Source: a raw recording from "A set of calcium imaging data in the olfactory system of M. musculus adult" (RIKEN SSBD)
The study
In vivo two-photon GCaMP imaging of the adult mouse olfactory system, from sensory neurons to mitral/tufted cells, comparing activity during nasal airflow and during odors at several dilutions.

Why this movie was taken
It is one trial of a concentration series that also includes blanks and guaiacol mixtures. A living, tracheotomized mouse expresses GCaMP3 (brighter when calcium rises) in mitral/tufted cells; that the strip shows their dendrites in glomeruli is inferred. Odor: mixture containing acetophenone, 1:8100 (from the file label; proportions unknown). Artificial sniffing, one cycle per 0.6 s (inferred). Stimulus times are not recorded; onset near 55 s is inferred from other sampled trials of the series, offset unknown. Both panels show the same 509 x 24 µm strip, 0.66 µm per displayed pixel. Top: fluorescence, lightly smoothed. Bottom: dF/F against the 48-53 s mean, 4 µm blur: black no change, red +30%, yellow +80%, white +150% or more, blue -25%, cyan -50%. 207 frames, 0.106 s apart, each the mean of 3 scans, cover 48.0-69.8 s of a 73 s recording. No motion or bleaching correction; detector offset not subtracted, so dF/F sizes are approximate.

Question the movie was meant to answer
Does fluorescence in this strip change during the trial, and if so where, when and in which direction?

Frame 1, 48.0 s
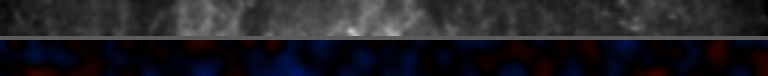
The strip probably crosses several glomeruli of the olfactory bulb, the neuropil knots where sensory axons carrying one type of odorant receptor excite the apical dendrites of mitral and tufted cells. Those dendrites carry GCaMP3, so calcium entering through glutamate receptors and voltage-gated channels makes them brighter. Periglomerular and short-axon cells, unlabelled here, are known to restrain both the sensory terminals and these dendrites, so an odor can excite some glomeruli and suppress others. Because the mouse is tracheotomized, air is drawn through the nose independently of its breathing, and the airflow itself can drive some sensory neurons. The trial asks which dendrites respond to a dilute acetophenone-containing mixture, and in which direction.

Several seconds before the inferred onset, the dendrites sit close to their baseline average. A single moment cannot tell rest from one point of an airflow-driven cycle. Resting fluorescence is uneven: two broad brighter territories, one with small intense spots, lie between dimmer neuropil, probably reflecting differences in dendrite density, GCaMP3 level or resting calcium. Brightness alone therefore does not identify active cells. Against the baseline mean, only weak, scattered patches of both signs appear, and they do not follow those territories, so photon noise is enough to explain them at this instant.

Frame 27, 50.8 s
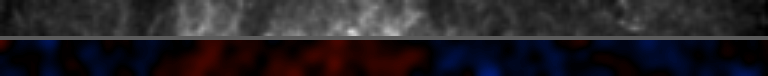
Before the inferred odor onset, mitral/tufted dendrites are already active, and whole territories change together. The two bright territories rise about every 0.6 s, at 48.4, 49.0, 49.6, 50.2 and 50.8 s, and dip between, averaging 5-10% to either side of baseline. All the dimmer neuropil beyond the second territory, out to its far end, does the reverse by about 5%, rising for instance at 49.4 s while they dip, with a sharp border between. Only the end beyond the first territory stays near noise.

The interval matches the inferred artificial sniff, so airflow probably drives this rhythm. In rats, odorless air passed through the nose gives some mitral/tufted cells a breathing-like rhythm, which mechanosensitive sensory neurons may supply (PMC3027679). The offset between territories suggests that each receives its airflow input at a different delay; local inhibition could add to it. Tissue moving in depth with airflow remains possible, although fine structure holds its place. Any odor response must exceed this cycling.

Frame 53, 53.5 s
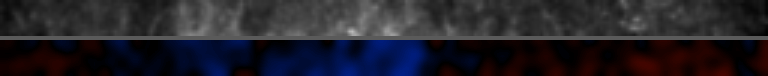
Mitral/tufted dendrites keep cycling in antiphase, with no sign yet of an odor response. The two bright territories fall about 5-10% below baseline at 51.2 and 51.7 s, rise about 5-10% above it near 52.0 and 52.6 s, cross baseline at 53.1 s and dip at 53.5 s, while the dimmer neuropil moves oppositely. Each crest follows the last by 0.6 s, strengthening the case for airflow-locked input.

The phases are not exactly two opposites. At 52.1 s the second territory is still raised while the first has nearly returned to baseline, and at 53.1 s the far dim neuropil is still slightly raised after the part beside the border has fallen. These lags are only some tens of milliseconds, far smaller than the gap between bright and dim units. Separate glomeruli probably receive input with different latencies, or inhibition shapes them differently. GCaMP3 decays slowly, so such rapid falls keep depth motion in play, although the structures hold position. The end beyond the first territory stays near noise.

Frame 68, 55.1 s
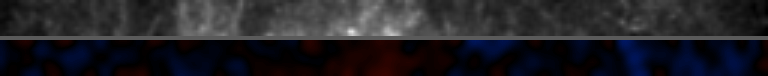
The mitral/tufted dendrites are still following the inferred airflow rhythm, with no separable odor response around the inferred onset. Both bright territories peak near 53.7-53.8 and 54.3 s, by about 8-10% at most, then dip at 54.8 s while the dim neuropil beyond the border rises. The next beat, due near 55.0 s, is weak: the second territory reaches only about 4%, and the first stays at baseline.

Folded onto a 0.6 s sniff, the beats form one smooth cycle, rising over about 0.3 s and falling over a similar time. That probably reflects a burst of sensory input each sniff, followed by calcium clearance, with GCaMP3 smoothing both. The first territory runs slightly ahead: it is low at 54.0 s while the second is near baseline, and at 55.1 s only the second remains slightly raised. This supports different input timing or inhibition between glomeruli over uniform brightness changes, though depth motion could still contribute. Any odor drive may need further sniffs to emerge.

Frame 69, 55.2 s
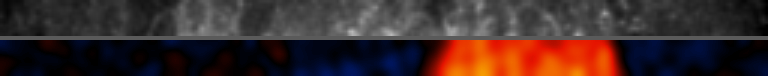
Mitral/tufted dendrites in one part of the strip have just fired the first response that clearly exceeds the airflow rhythm. Within one 0.1 s frame, the dim neuropil just beyond the second territory's border goes from slightly below baseline to roughly 35-60% above it. Its fine strands brighten in place, while dendrites on both sides stay at or just below baseline.

Timing near the inferred onset suggests the odor has reached sensory neurons feeding this neuropil, whose synchronized glutamate release drives calcium into many dendrites together; a spontaneous glomerular burst remains possible until it recurs. In a blank trial of the series this neuropil gains only about 10% at the same moment, in step with the outer neuropil. The roughly 115 µm responding zone could be one large glomerulus or two adjoining ones; the median effective diameter in mice is about 78 µm (PMC12686850). Its sharp far edge supports the earlier hint that the outer dim neuropil is a separate unit, and argues against depth motion here. Weak dips in the neighbours, including the second territory, match their ordinary cycling, so lateral inhibition cannot yet be inferred.

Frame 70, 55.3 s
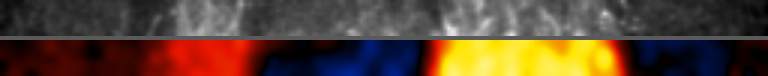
A second group of mitral/tufted dendrites has joined the response, about 0.1 s after the first. The first bright territory goes from near baseline to roughly 30% above it in one frame, at a point in the sniff when it usually dips, so ordinary airflow drive is a poor explanation. The neuropil that fired at 55.2 s climbs further, to about 80-100%, within the same sharp borders.

Two separated units firing almost together make a shared odor input more likely than a spontaneous burst in one glomerulus. The later, weaker unit may carry a receptor less sensitive to this mixture; in other work, stronger drive brings shorter latency. GCaMP3's slow rise could exaggerate that lag.

The second bright territory, lying between them, stays about 5% below baseline, and the outer neuropil about 3% below. That selectivity argues against depth motion, but the second territory's dip matches its usual phase, so inhibition remains unproven. The end beyond the first territory rises only weakly.

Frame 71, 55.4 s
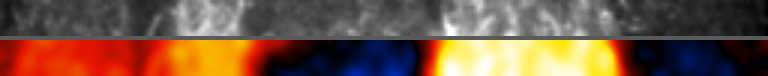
Mitral/tufted dendrites at the end beyond the first bright territory have now joined, making at least three responding regions recruited within about 0.2 s. This neuropil climbs from roughly 5-10% to 30-40% above baseline, so its weak rise at 55.3 s was probably the start of a real response. A narrow, less active gap separates it from the first territory, suggesting another glomerulus. The first territory reaches about 60-65%, and the neuropil that fired first about 100-150%.

The second bright territory stays slightly below baseline between them, by about 3% on average, so activity is not simply spreading through neighbouring tissue. Separate sensory inputs with different strengths or latencies fit better; in other work, odor onsets in different mouse glomeruli spread over about 150 ms (PMC6397951). Calcium accumulation and GCaMP3's slow rise probably explain the continuing climb. The second territory also dipped one inferred sniff earlier, at 54.8 s; its next expected rise, near 55.6 s, will better test for inhibition. The outer neuropil likewise remains slightly low.

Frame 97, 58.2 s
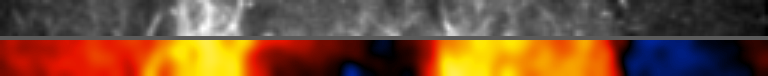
The odor response has moved from recruitment to unequal maintenance, with a calcium pulse from every sniff riding on it. The neuropil that fired first peaks above 150% by 55.8 s, then falls in steps to about 55-75% now. The first bright territory peaks near 125% at 55.9 s and then swings each sniff between about 80% and 105-115%. The end region peaks near 55% and eases to 25-30%. In a blank trial the end region alone also rises, by up to 20%, so part of its response may be residual odor or altered airflow. Receptor adaptation or feedback inhibition probably trims the strongest input most.

The second bright territory stays slightly low until about 55.7 s, then pulses to 15-25% at 55.9, 56.6, 57.1 and 57.7 s, so its early dip was not lasting inhibition. Both bright territories now crest where their sniff cycle used to dip, which suggests odor has retimed their drive.

The outer neuropil instead averages about 8% below baseline, touching baseline only near 57.8 s, and its rhythm is damped. Suppression is likely. In other work, suppressed mitral/tufted calcium nearly always accompanies reduced glutamate input (PMC8059884), which favors weaker sensory input over lateral inhibition.

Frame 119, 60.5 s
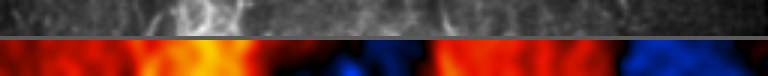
Mitral/tufted dendrites still receive a fresh pulse with each sniff while the response fades unequally. The first bright territory peaks near 95-105% at 58.4, 58.9, 59.5 and 60.2 s, with troughs of 60-70%, so its pulses hardly weaken. The neuropil that fired first fades more, its peaks easing from about 65% to 55% and its troughs from about 40% to 30%. Adaptation or inhibition probably weakens that unit's drive, though declining odor would look similar.

Before odor these units were nearly opposite; now the neuropil that fired first leads by only about 0.1 s. The change lies mainly in the bright territories, whose pulses have moved by about 0.2 s, while the first-firing neuropil has shifted little. The second territory pulses with the first, reaching about 20% and falling to baseline between, so odor probably retimes its input too.

The outer neuropil remains about 10% low at both peaks and troughs, strengthening the case for sustained suppression. In the gap between the end region and the first territory, a slender process absent before odor slowly becomes distinct from about 58.5 s, perhaps a dendrite accumulating calcium.

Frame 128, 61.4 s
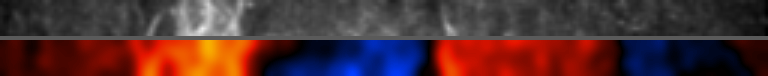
The odor drive is probably ending while the airflow rhythm carries on. Near 60.7 s the first bright territory pulses to about 90%, the neuropil that fired first to about 45-50%, and the second territory to about 15%. On the next beat, at 61.2 s, the first-firing neuropil still rises from about 20% to 35% and the outer neuropil recovers from about 12% below baseline to baseline by 61.3 s, but the first territory shows only a shoulder near 65% and the second keeps falling, to 10% below baseline. A pause in airflow would have silenced every unit, so loss of odor from the inhaled air is the simpler reading. At 61.4 s the first territory sits near 50% and the first-firing neuropil near 20-25%, with GCaMP3 decay slowing the apparent fall.

The end region lags, peaking near 25% around 60.8 s before falling to about 10%, so its input probably arrives later or lasts longer.

The outer neuropil's recovery falls close to its usual place in the sniff, so it probably marks the return of its normal input rhythm as odor suppression lifts.

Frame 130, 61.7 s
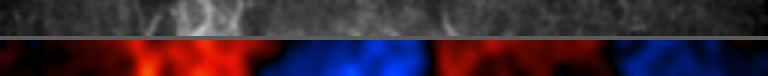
Mitral/tufted dendrites in the odor-excited regions are losing calcium together as odor drive withdraws. The first bright territory falls from about 50% to 25-30% above baseline, the neuropil that fired first from about 20-25% to 10%, and the end region to about 5%. The first-firing neuropil and the outer neuropil both rose on the preceding beat, so this is not a halt in airflow. The smooth decline, roughly halving every 0.3-0.4 s, probably reflects calcium clearance and GCaMP3 decay with little new input.

The second bright territory sits about 13% below baseline, lower than the troughs of its earlier rhythm, and the rise its pre-odor timing predicts around 61.6 s does not appear. Since that baseline averaged over airflow-driven pulses, losing its own response to airflow could lower it; inhibition outlasting the odor is an alternative.

The outer neuropil slips back to about 8% below baseline, as expected in the falling half of its sniff cycle.

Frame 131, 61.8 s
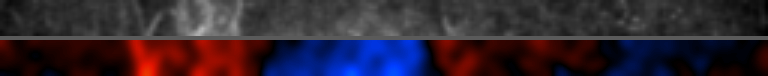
Mitral/tufted dendrites in the odor-excited regions keep losing calcium, with no fresh odor pulse to refill them. The first bright territory drops from about 25-30% to 15-20% above baseline in one frame, and the first-firing neuropil from about 10% to 5%, now patchy. Both fit calcium clearance and GCaMP3 decay after the odor has left.

The loss is uneven: the slender process in the gap between the end region and the first territory stays near 25%, while the first territory's interior falls further. It probably belongs to a different cell, or holds calcium longer, since the neighbouring fine strands keep their places.

The second bright territory remains about 15% below baseline. The outer neuropil climbs from about 8% to 3% below baseline, starting its next rise half a second after the last crest. That timing fits its ordinary airflow rhythm, so release from lateral inhibition is not needed to explain it.

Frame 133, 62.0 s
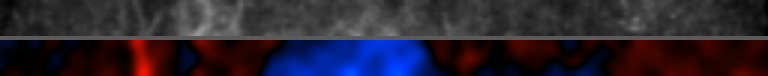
The outer neuropil's mitral/tufted dendrites rise with the next sniff, reaching about 5% above baseline at 61.9 and 62.0 s across the whole unit. This crest comes 0.6-0.7 s after its recovery at 61.3 s and falls where its pre-odor rhythm predicts, so airflow is still running and this unit has regained its normal drive. Its suppression therefore ended within about a second of the fall in its neighbours' activity, which fits either returning sensory input or lifted inhibition.

The odor-excited regions show no matching pulse on top of their decline. The first territory's interior falls to about 3-10%, the first-firing neuropil to a patchy 0-5%, and the end region to near baseline. The slender process beside the first territory stays near 20-25% as everything around it fades, so its calcium probably outlasts the odor.

The second territory remains about 16% low. With airflow continuing, either its sensory neurons no longer answer the airflow well or inhibition is holding its dendrites down.

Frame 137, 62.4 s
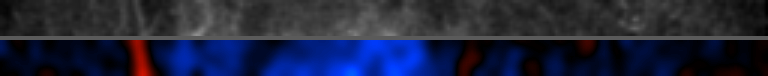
Mitral/tufted dendrites in the first bright territory now fall below their baseline, from about 3% above at 62.0 s to roughly 12% below by 62.4 s, joining the second territory at 13-17% below. In a blank trial both stay within about 5% of baseline on average and keep cycling, so bleaching alone does not explain the drop. Adapted sensory neurons that answer airflow less, inhibition outlasting the odor, or slow potassium currents could all hold calcium down. The second territory responded only weakly to odor, so intrinsic fatigue of its own dendrites is the less likely cause there. The first-firing neuropil settles slightly below baseline, apart from a small patch near its border.

The outer neuropil swings from about 5% above baseline to 6% below at 62.3 s and begins to recover, the falling half of its normal sniff cycle, with no sign of renewed suppression.

The slender process beside the first territory holds near 20%. Neighbouring strands keep their positions, so sustained calcium is likelier than displacement.

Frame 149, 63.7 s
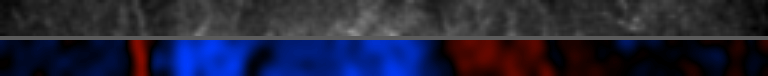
Airflow keeps driving some mitral/tufted dendrites while the bright territories stay depressed. The outer neuropil crests at about 62.6, 63.1 and 63.7 s, one sniff apart, swinging between about 4% above and 8% below baseline. The neuropil that fired first recovers the same rhythm, rising to about 3% at 63.1 s and 8% at 63.7 s, strongest in the roughly 70 µm nearest the border. That uneven recruitment allows for two adjoining units within the earlier 115 µm zone. Its sensory neurons therefore answer airflow again within about two seconds of the odor fading.

The first bright territory sinks further, to about 20% below baseline, with almost no cycling. The second stays about 15% low but shows small rises near 62.7 and 63.3 s, at its pre-odor timing. The suppression is therefore specific to certain glomeruli; adapted sensory input or lasting inhibition could cause it. The slender process eases only to about 15%.

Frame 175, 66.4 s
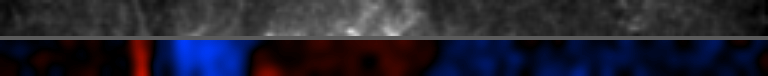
Mitral/tufted dendrites in the second bright territory are regaining their airflow rhythm beat by beat. Their crests climb from about 6% below baseline at 64.0 s to near baseline at 64.5, 65.1 and 65.8 s and about 4% above at 66.4 s, while troughs ease from about 15% to 10% below. The timing matches the rhythm before odor. The outer neuropil cycles steadily meanwhile, by about 5% either way, so airflow has been constant and what recovers is this glomerulus's response to it.

The first-firing neuropil does the opposite. It pulses to about 10% at 64.3 s and 9% at 64.9 s, then its beats shrink until it lies 5% low at 66.4 s. A strongly excited unit can thus recover briefly and then fade, which simple recovery from receptor adaptation does not predict; delayed inhibition or shifting sensory input might.

The first bright territory stays about 20% low with almost no cycling. Lingering adaptation, inhibition or slow potassium currents could hold its calcium down. The adjoining slender process stays near 15%.

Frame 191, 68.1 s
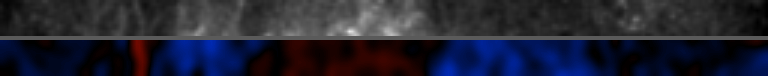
The second bright territory's mitral/tufted dendrites have their airflow rhythm back almost in full, rising about 3-5% above baseline at 66.4, 66.9, 67.6 and 68.1 s and falling to about 8% below between, once per 0.6 s sniff. The outer neuropil rises during those lows, by about 5% at 66.7, 67.4 and 67.9 s, so the two units again answer the same airflow at opposite times, as before odor. Their steady offset suggests that it is a property of each unit's input rather than of the odor.

The first-firing neuropil does not share this recovery. It sinks from about 5% to 10% low and its cycling nearly vanishes. In a blank trial it stays near baseline and cycles normally, so bleaching is a poor explanation. The first bright territory eases from about 20% to 11-18% low, and a faint rhythm returns. These two units responded most strongly, so adapted sensory input or lingering inhibition is a good explanation; in other work, adaptation after prolonged odor is largely peripheral (PMC4585128).

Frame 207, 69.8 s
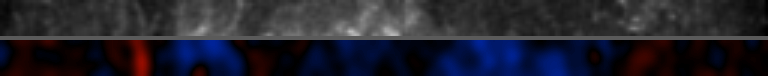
Odor excitation has not returned by the end of this movie, and the mitral/tufted dendrites recover unequally. The second bright territory keeps a regular airflow rhythm, cresting at about 5-7% near 68.2, 68.7 and 69.4 s with lows of 6-8% below baseline between, so each sniff still reaches it. The outer neuropil also keeps its opposite rhythm, with crests near 68.4, 69.2 and 69.7 s, though the first two only reach baseline; its lows are near 10% below. Its input probably varies a little from sniff to sniff.

The first territory stays about 10-17% low with a faint rhythm, and the first-firing neuropil 5-11% low with almost none. A blank trial shows much smaller declines in these units, and fine structure elsewhere holds position, so bleaching or displacement does not explain most of the loss. Adapted sensory input or lingering inhibition in the strongest responders fits better. The slender process beside the first territory is still raised by about 13%, the longest-lasting excitation in the strip.

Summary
In the olfactory bulb, sensory axons excite mitral/tufted dendrites within glomeruli, while local interneurons restrain them; GCaMP3 reports the resulting dendritic calcium. Before odor (48-55 s), neighbouring territories cycled by about 5-10% at different phases of a 0.6 s sniff, probably driven by airflow. At 55.2 s one 115 µm neuropil zone abruptly fired, followed by the first bright territory at 55.3 s and the end region by 55.4 s. Peaks exceeded 150% and reached about 125% and 55% respectively. The second bright territory joined weakly from 55.9 s. Excitation then declined unequally, with a pulse from every sniff riding on it. Adaptation, feedback inhibition or falling odor could explain the decline. The outer neuropil averaged 8-10% low during the response, with a damped rhythm. From about 61 s the odor drive fell away and calcium collapsed by 62.4 s. Airflow probably never paused: the outer neuropil kept its 0.6 s rhythm without a gap. The second territory undershot to 15% low and regained its rhythm by about 66 s. The first territory fell to 20% low and recovered only partly; the first-firing zone pulsed again at 63-65.5 s, then sank to about 10% low.

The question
Largely answered. Fluorescence clearly changes: 55.2-55.4 s shows selective rises in three regions, far larger than the airflow cycling. In a blank trial the first-firing zone gains at most about 15% for one beat and the bright territories keep cycling near baseline, so odor is the likely cause. The end region is less specific, since it rises up to 20% in the blank as well. Decreases occur in the outer neuropil during the response, in both bright territories by 62.4 s, and in the first-firing zone and first territory at 69.8 s. The blank shows much smaller declines, and lateral drift stays below 1 µm, so bleaching and displacement explain little of them. Adaptation and inhibition cannot be separated here. Stimulus times are not recorded; the collapse places the end of odor near 61 s, a guess from timing alone.

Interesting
1. Odor shifts the sniff pulses of both bright territories by about 0.2 s, bringing them almost into step with the first-firing zone, which shifts little (57-61 s). Their old timing persists in the blank. Odor and airflow may drive the same glomerulus at different sniff phases. Good confidence in the shift; record airflow and image sensory terminals at faster frame rates.

2. The outer neuropil dips while nearby units are excited and recovers within about a second as they fade. At 1:100 of the same mixture it rises instead. This could be lateral inhibition or reduced sensory input; other work favors reduced input (PMC8059884). Low to moderate confidence; image sensory terminals alongside dendrites and block GABA receptors locally.

3. After odor, glomeruli lose and regain their response to constant airflow independently, and the second territory loses it although odor barely excited it. Receptor adaptation or lasting inhibition could do this. Moderate confidence; test airflow and odor pulses during recovery.

4. A slender process beside the first territory emerges slowly from about 58.5 s, peaks after the odor and stays raised to the end. The same process lights up in three other odor trials but not in the blank, fading within about 5 s after guaiacol mixtures. Sustained calcium in one cell is likely, its type unknown. Image it in depth and label it.

